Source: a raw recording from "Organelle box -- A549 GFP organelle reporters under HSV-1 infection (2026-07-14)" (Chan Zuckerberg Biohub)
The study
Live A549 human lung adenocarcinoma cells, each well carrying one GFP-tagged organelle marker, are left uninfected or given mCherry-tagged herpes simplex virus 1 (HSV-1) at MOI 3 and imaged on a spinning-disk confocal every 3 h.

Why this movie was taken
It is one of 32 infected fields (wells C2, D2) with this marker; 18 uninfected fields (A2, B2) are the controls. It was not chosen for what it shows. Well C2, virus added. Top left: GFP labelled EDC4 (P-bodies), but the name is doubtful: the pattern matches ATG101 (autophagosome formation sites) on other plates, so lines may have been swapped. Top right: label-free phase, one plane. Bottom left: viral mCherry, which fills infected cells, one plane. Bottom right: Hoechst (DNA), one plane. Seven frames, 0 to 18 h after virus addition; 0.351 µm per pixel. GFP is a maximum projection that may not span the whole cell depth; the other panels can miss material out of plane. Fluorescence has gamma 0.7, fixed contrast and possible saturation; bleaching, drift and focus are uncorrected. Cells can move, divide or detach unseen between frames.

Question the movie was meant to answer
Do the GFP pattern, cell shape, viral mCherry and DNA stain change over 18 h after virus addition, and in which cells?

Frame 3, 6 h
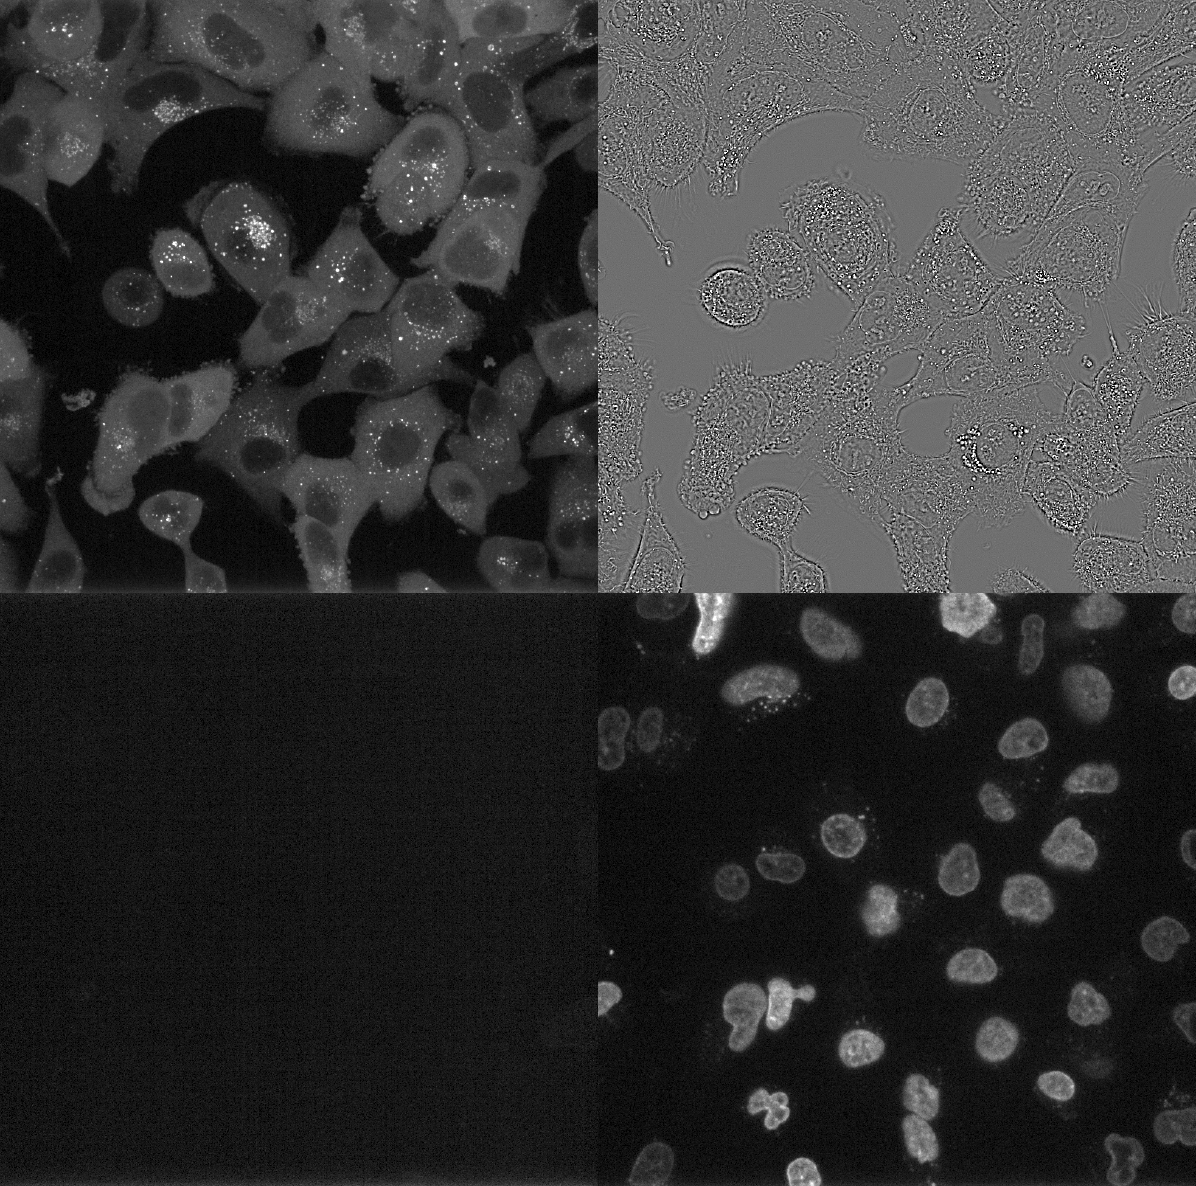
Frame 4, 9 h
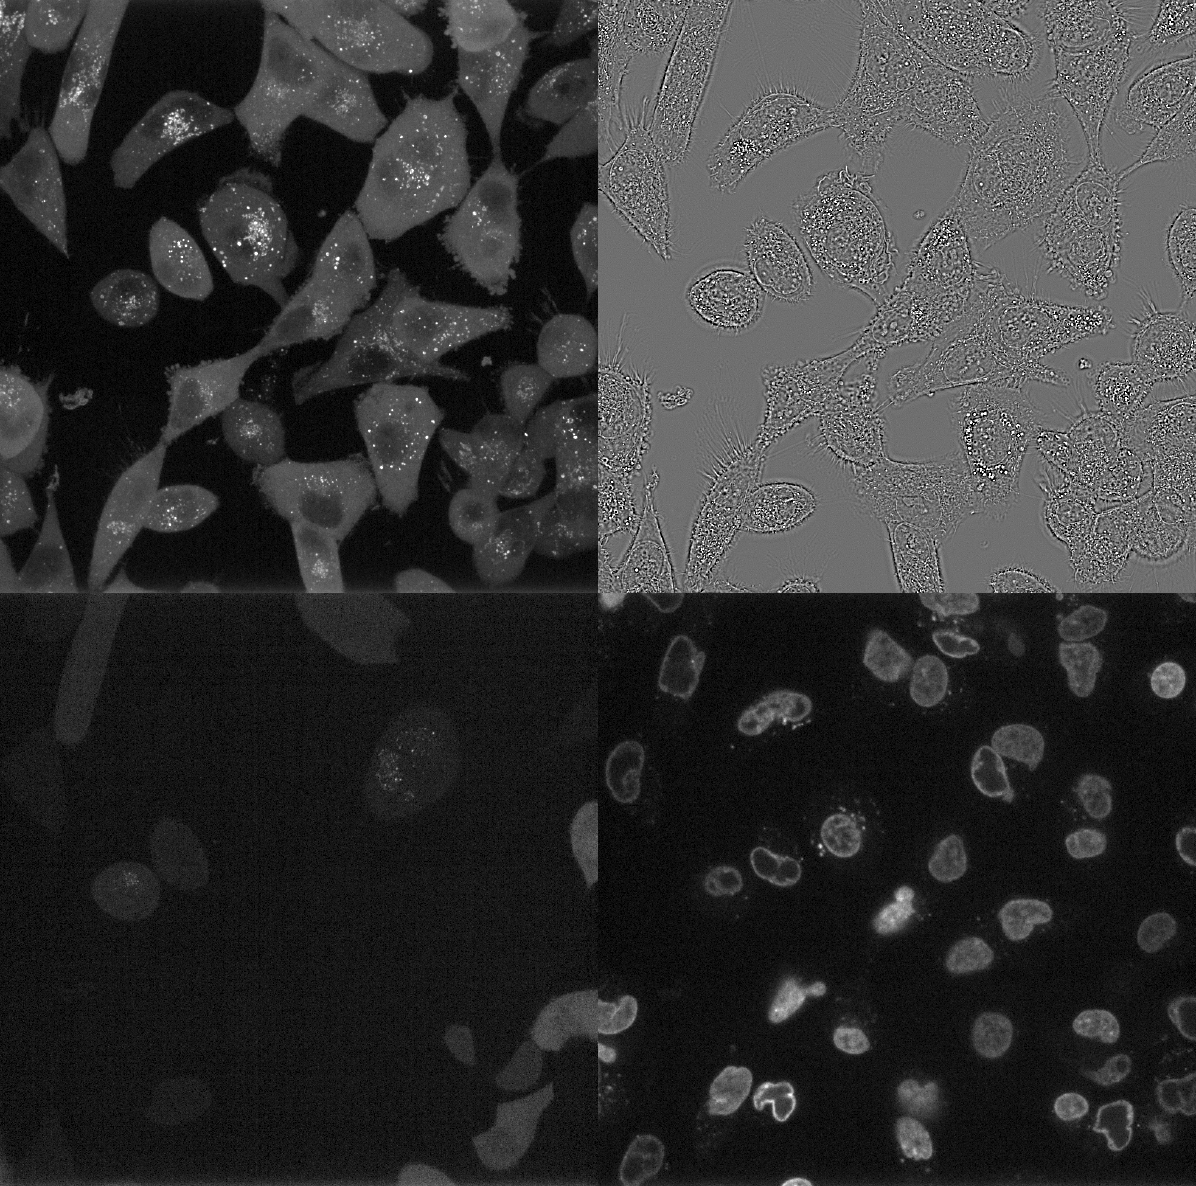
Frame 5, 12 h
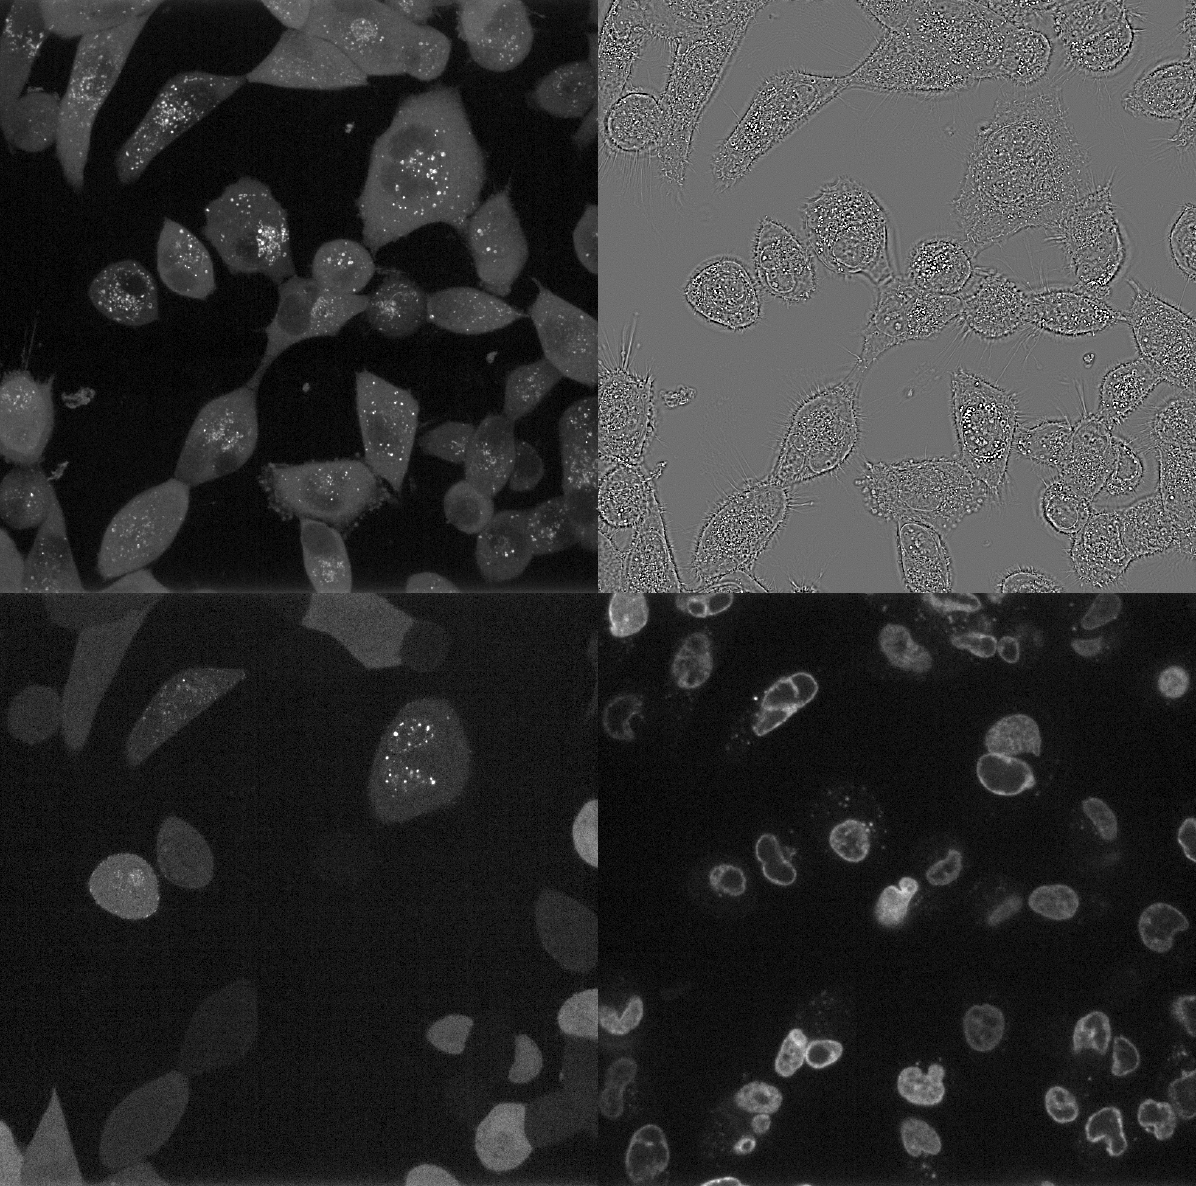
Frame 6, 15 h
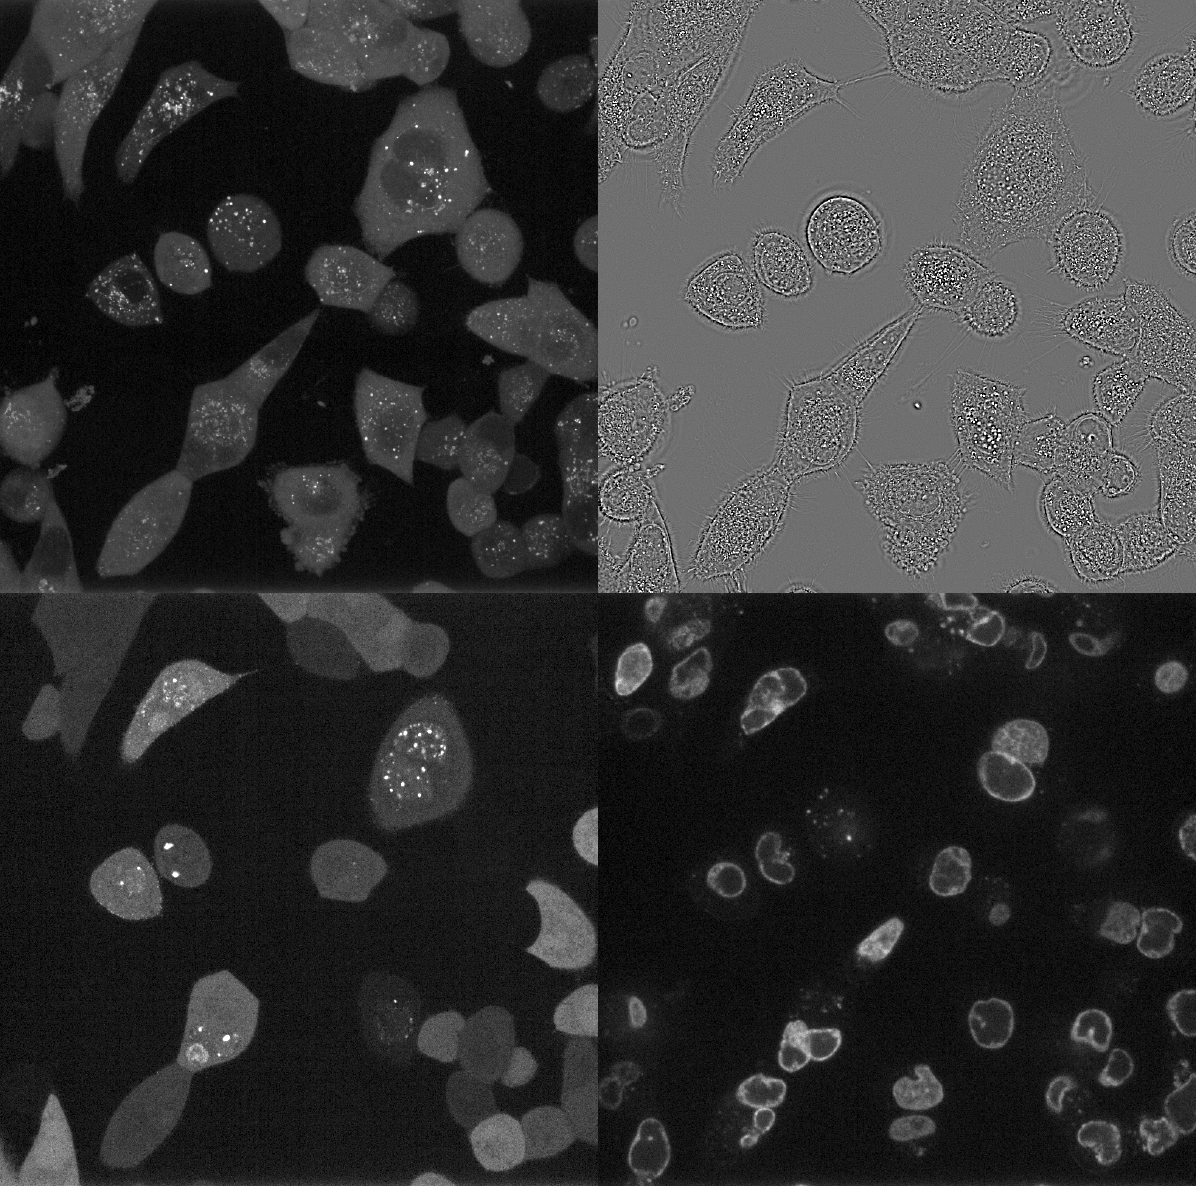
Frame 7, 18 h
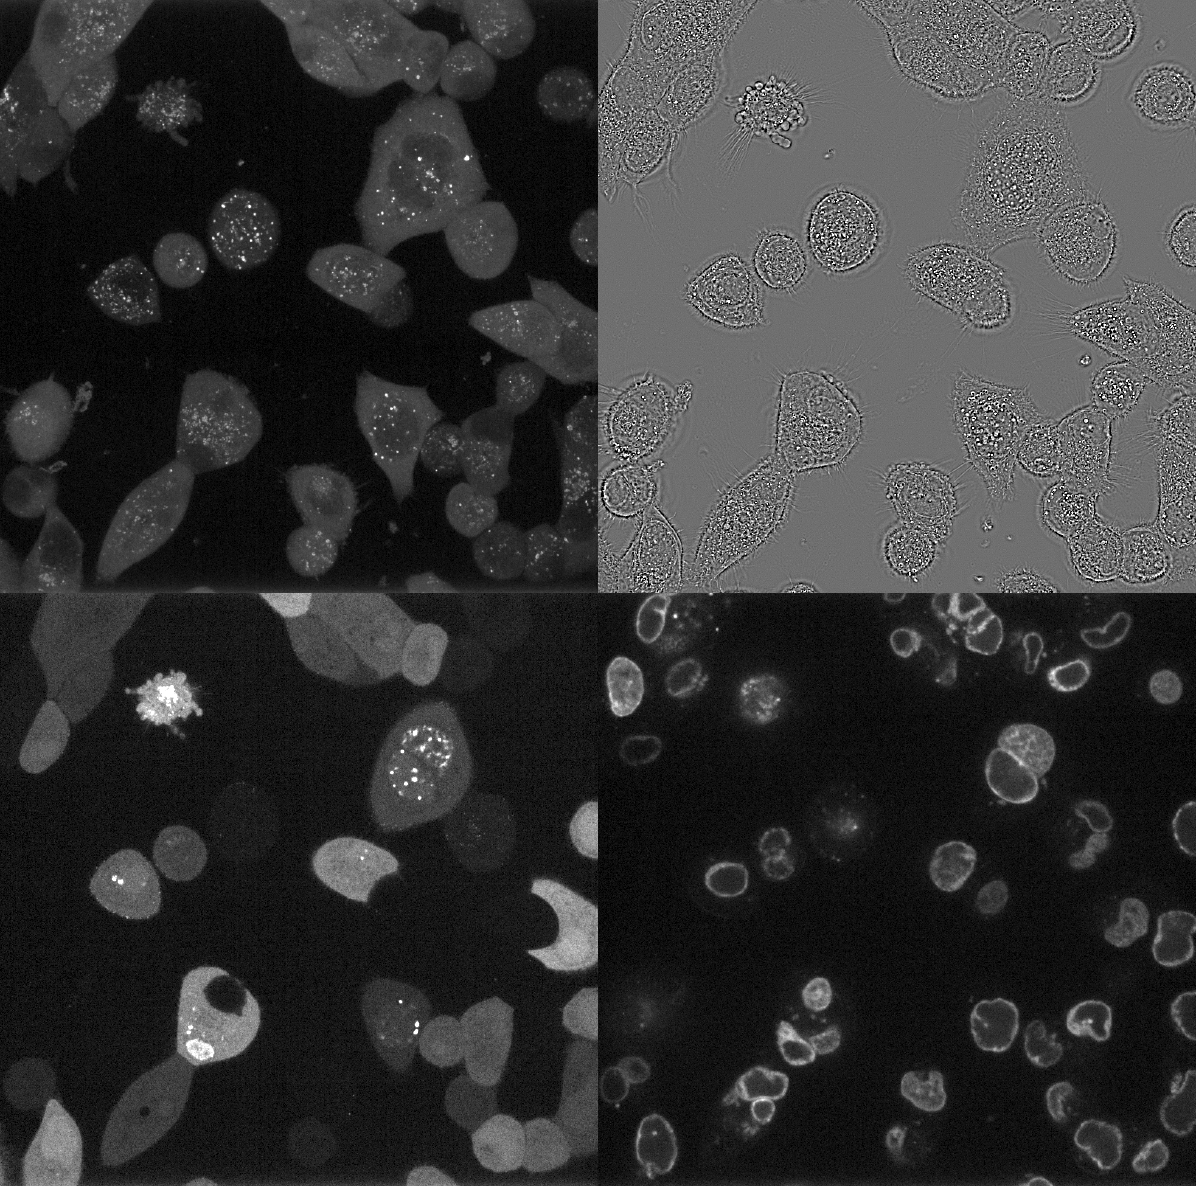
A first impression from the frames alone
Two nuclei in one apparent cytoplasm differ in chromatin state for at least 9 h although both hold viral reporter foci. Seen: two abutting cells with a border at 6 h have one outline by 9 h. From 9 to 18 h one nucleus is hollow with a chromatin rim while the other stays evenly stained, and mCherry foci sit inside both and intensify by 15 h. Established: expanding HSV-1 replication compartments push host chromatin to the nuclear rim. Inference: if the cells fused, the nuclei share viral proteins, so chromatin displacement may be limited nucleus by nucleus, for example by incoming genome number, genome silencing or cell-cycle state. Reporter entry into the even nucleus would then not require replication there. Overlap of two cells, with mCherry from one lying over the other's nucleus, remains the main alternative.

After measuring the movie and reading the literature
Two nuclei in one infected cell respond differently
After two herpes-infected lung cells apparently merged, one nucleus had its DNA pushed to the rim while its neighbour, holding as much viral reporter, kept its DNA spread throughout for nine more hours; in most other merged cells counted, the lagging nucleus caught up.

Two decisive tests cannot be run: no membrane label or z-stack proves one cytoplasm, and no viral DNA label shows which nucleus replicates virus.

HSV-1 replication compartments normally grow and push host chromatin to the nuclear rim (PMC6832731). The first reader noticed a binucleate cell in which only one nucleus did so. The pixels bear this out in 1 cell over 4 of 4 frames. Two separate cells at 0 h abut at 3 h, overlap at 6 h with a visible border, and share one outline from 9 h. Both nuclei are even at 6 h. From 9 h the lower is hollow (rim-to-core Hoechst 3.0-4.0); the upper stays at 1.2-1.3.

One cytoplasm is likely. GFP around the two nuclei differs 1.16-1.22-fold before 9 h and 0.96-1.00 afterwards; mCherry matches within 7%, while two unfused pairs differ 1.24-1.72-fold. Against it, small edge samples differ at 9 h. Overlap stays at about 10%.

mCherry foci are dense in both nuclear outlines and rare outside. The hollow nucleus leads at 9 h; the even one overtakes from 12 h. Diffuse nuclear reporter is near equal from 12 h. Foci do not match resolved chromatin holes, so reporter in a nucleus does not report margination in this cell. What the reporter is fused to, if anything, is unknown.

Other fields make this more ordinary. Of nine multinucleate cells followed in four infected movies, five show measured discordance at some frame, but six end with all nuclei rimmed or nearly so. In C2_12 ratios of 5.2 and 1.4 at 9 h become 3.1 and 3.5 by 15 h. In D2_6 a late-joining nucleus lags, then gains a rim. A second D2_6 cell looks discordant to 15 h, but the measurement supports this clearly only at 9 h; D2_12 has a one-frame case. Nine-hour discordance is therefore measured in 1 of 9. Hollow nuclei are nearly absent in two of two controls.

Best reading: cells at different infection stages fused and each nucleus kept its own state. A plain lag (about 55%) is likelier than a nucleus lacking a productive genome or blocked (about 25%), because most others catch up. Genome number, silencing and cell-cycle causes are untested; limited numbers of active genomes per cell are known (PMC6546242).

No paper accompanies the record. Ten searches of open-access titles and abstracts, with passages from six papers, gave margination, stage differences between cells and HSV syncytia separately, not discordant nuclei in one syncytium. Next: membrane label with z-stack, then ICP8 and viral DNA in each nucleus.

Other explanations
1. Two overlapping, unfused cells: about 10%. For: no membrane label; GFP is a projection; mCherry and Hoechst are single planes; thin-edge spot samples differ at 9 h. Against: GFP ratio falls from 1.16-1.22 to 0.96-1.00 at fusion, mCherry matches within 7%, while two unfused pairs differ 1.24-1.72; foci are about 30-160 times denser in E's outline than in cytoplasm at 12-18 h, 4 times at 9 h.
2. Optical section through E's top or bottom, so a rim is missed: about 5%. For: single plane. Against: sharp edge and mottled texture in four frames, hand-outlined area 149-171 µm² vs R 114-172 µm².
3. E has no productive genome, or is blocked (silencing, exclusion, cell-cycle state): about 25%; cannot be separated from lag without viral DNA label.
4. E's foci are replication compartments too small to displace chromatin: open. They do not match resolved Hoechst holes, but gamma, blur and small size limit that test.
5. Display, saturation or splice artefact: rejected; Hoechst is unsaturated and both nuclei lie in the same plane of the same frame.

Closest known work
Nearest, PMC6832731 (passages opened; abstract): HSV-1 progressively moves host chromatin to the rim as replication compartments grow. Same: the hollow nucleus. Differs: nothing on discordant nuclei in one cytoplasm in the parts read. What is left as new is only the side-by-side discordance within one apparent cytoplasm, with reporter equal in both.
PMC6546242 (passage opened): usually a single-digit number of incoming genomes start expression and replication per cell. Same: a reason nuclei could differ. Differs: nothing on syncytia in the passage returned.
PMC7948757 (passages opened): different infection stages co-occur between cells. Differs: between cells, not nuclei sharing cytoplasm.
PMC8537622 (passages opened): HSV syncytia often hold no more than 10 nuclei. Differs: no comparison between nuclei in the passages returned.
PMC13757682 (passages opened): review of HSV-1 nuclear remodelling; no discordance in passages returned.
PMC12455921 (passages opened): HCMV syncytia stained for IE1/2; no discordance in passages returned.
PMC4810564, PMC9241892 (not opened, abstracts only): superinfection exclusion, a possible cause.

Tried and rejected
Population rim/core score: 16 of 65 bright mCherry-positive nuclei at the last frames scored even, but crops show most are misfocused, dying, lobed or actually rimmed, so there is no usable base rate for even infected nuclei; this leaves open how often an unfused infected nucleus stays even. mCherry-Hoechst texture correlation: no relation. Integrated Hoechst not used as DNA content: one plane, and stain rises in both nuclei. The radial ratio misses visible rims in some nuclei (D2_12 concordant pair 1.34/1.25 at 15 h) and fails on small or misfocused ones (D2_6 left edge after 9 h), so low ratios were checked by eye. Automated same-cytoplasm pair search missed known fused cells, so it is not a census. Could the movie's processing produce it? GFP projection could hide stacked cells; the single mCherry and Hoechst planes could miss a rim or foci above or below; 3 h sampling hides the fusion itself. None of these readily gives one hollow and one mottled nucleus in the same plane in four frames. No averaging is involved.

